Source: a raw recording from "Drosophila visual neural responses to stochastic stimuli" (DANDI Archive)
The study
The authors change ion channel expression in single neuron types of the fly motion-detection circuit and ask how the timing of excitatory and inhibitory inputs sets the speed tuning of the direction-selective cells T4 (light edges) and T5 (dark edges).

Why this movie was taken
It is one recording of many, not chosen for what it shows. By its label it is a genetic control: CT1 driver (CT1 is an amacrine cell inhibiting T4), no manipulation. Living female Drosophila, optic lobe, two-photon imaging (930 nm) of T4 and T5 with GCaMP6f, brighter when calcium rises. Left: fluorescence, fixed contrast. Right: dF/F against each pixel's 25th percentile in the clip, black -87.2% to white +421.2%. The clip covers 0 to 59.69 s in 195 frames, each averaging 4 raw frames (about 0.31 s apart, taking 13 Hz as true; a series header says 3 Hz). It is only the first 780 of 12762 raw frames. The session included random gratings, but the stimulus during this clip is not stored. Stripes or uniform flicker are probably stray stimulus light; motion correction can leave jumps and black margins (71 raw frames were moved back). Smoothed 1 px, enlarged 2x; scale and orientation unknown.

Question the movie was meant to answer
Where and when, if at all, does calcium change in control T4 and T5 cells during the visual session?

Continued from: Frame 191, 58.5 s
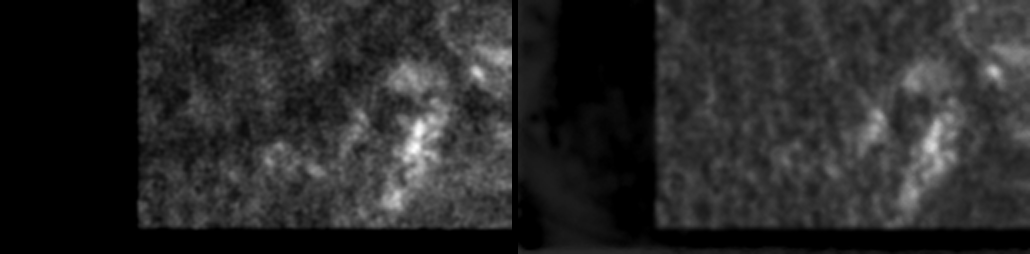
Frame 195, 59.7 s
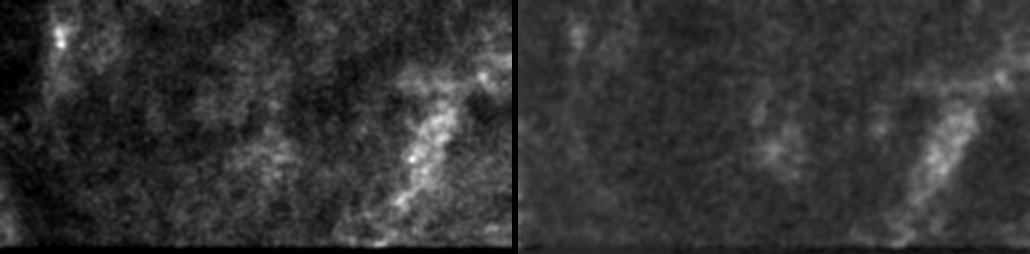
The oblique strip of T4 or T5 processes keeps its calcium high to the end of the clip, while some neighbours recruited with it fall silent. The patch across the dark profile has shrunk by 58.8 s and is only weakly raised by 59.1 s, so its drive probably stopped, although refocusing may have sped the loss. The strip holds its place and shape as the wide margin closes and dims only modestly by 59.7 s, so its earlier spread was probably real, and roughly 2 s of signal suggests sustained or repeated drive.

The spot beyond the strip is strong around 59.1 s, then weakens, leaving a thin process that seems to link the two. A diffuse central spot is raised at 59.1 and 59.7 s, and the uncovered marginal strip only slightly. Strip and central spot together closely repeat the pattern of 10.2 to 10.8 s, about 48.6 s earlier, in the same order. Spontaneous activity would hardly reproduce such a map, so a stimulus sequence has probably started again, as the four crossings about 12 s apart in between also suggest. Direction tuning and CT1's contribution remain untested.

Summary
T4 and T5 neurons should signal an edge moving their preferred way when excitation builds before offset inhibition, including CT1's, cuts it off. In this control, calcium was low for several seconds at a time, then travelled across the neuropil in fast waves. After a quiet start, an oblique strip and a small central spot rose at 9.2 to 11 s. A front then ran along the lower edge and up the oblique band (11.4–13.8 s), and a second repeated it (23.7–25.5 s), ending at a ring of beaded processes. After near silence from 28.0 to 32.9 s, a wave entered from the opposite end: a beaded chain (33.5 s), a central core that saturated the dF/F range (34.5 s), then the far margin (35.7 s). Another retraced that reversed route (45.5–48.0 s). Each crossing took about 2 to 2.5 s, with about 10 to 12 s between starts. Between waves, a marginal strip (15.1–20 s), the ring (from 21.8 s) and a beaded group (37–43 s) flickered in place. Quiet followed until 57.5 s, when the strip and central spot of 9.2–11 s returned.

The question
Mostly yes. Calcium changes strongly and locally in control T4 and T5 cells, and its timing points to visual drive. Two other control flies show bursts at nearly the same times (about 12, 25, 34.5 and 47 s; zero-lag correlation of active area 0.74 and 0.76) and little activity before about 9 s. Within this fly, activity maps from 9 s on recur about 48.6 s later (correlation 0.57), and the other two flies also repeat at about 49 s. So a stimulus sequence of roughly 48 s, with four parts of about 12 s, probably drives these responses, although the stimulus itself is not recorded. Fast losses are less certain where focus changed, the wide blank margins mark stored images that jumped and were moved back, and the bright lower rim at 14.8 s is unreliable. The clip cannot separate T4 from T5 or identify layers, so direction tuning, speed tuning and CT1's contribution remain untested.

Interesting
1. The first two waves run one way along a route and the next two run back along it. This could be the eye's map of space traced by stimuli moving in opposite directions. I am confident of the reversal, and fairly sure that vision causes it, given the other flies. Aligning calcium with stimulus records and mapping receptive fields would test it.

2. Waves running the same way resemble each other (map correlation about 0.4 to 0.5) more than opposite waves do once one is reversed in time (about 0.1 to 0.2). Different T4 and T5 subtypes, each preferring one direction, may be recruited; imperfect alignment could also lower the match, so my confidence is moderate. Labelling one subtype and showing light and dark edges in several directions would help.

3. Some neighbours keep different time courses in place for seconds: a tuft and a rod differ at 17.2–20.0 s, and a beaded group and a central cluster peak at different moments at 39–43 s. They may be separate cells or branches, or respond to another part of the stimulus. I am fairly sure they differ, but not why. Repeating identical stimuli, with a calcium-insensitive reference dye to measure motion, would separate these.

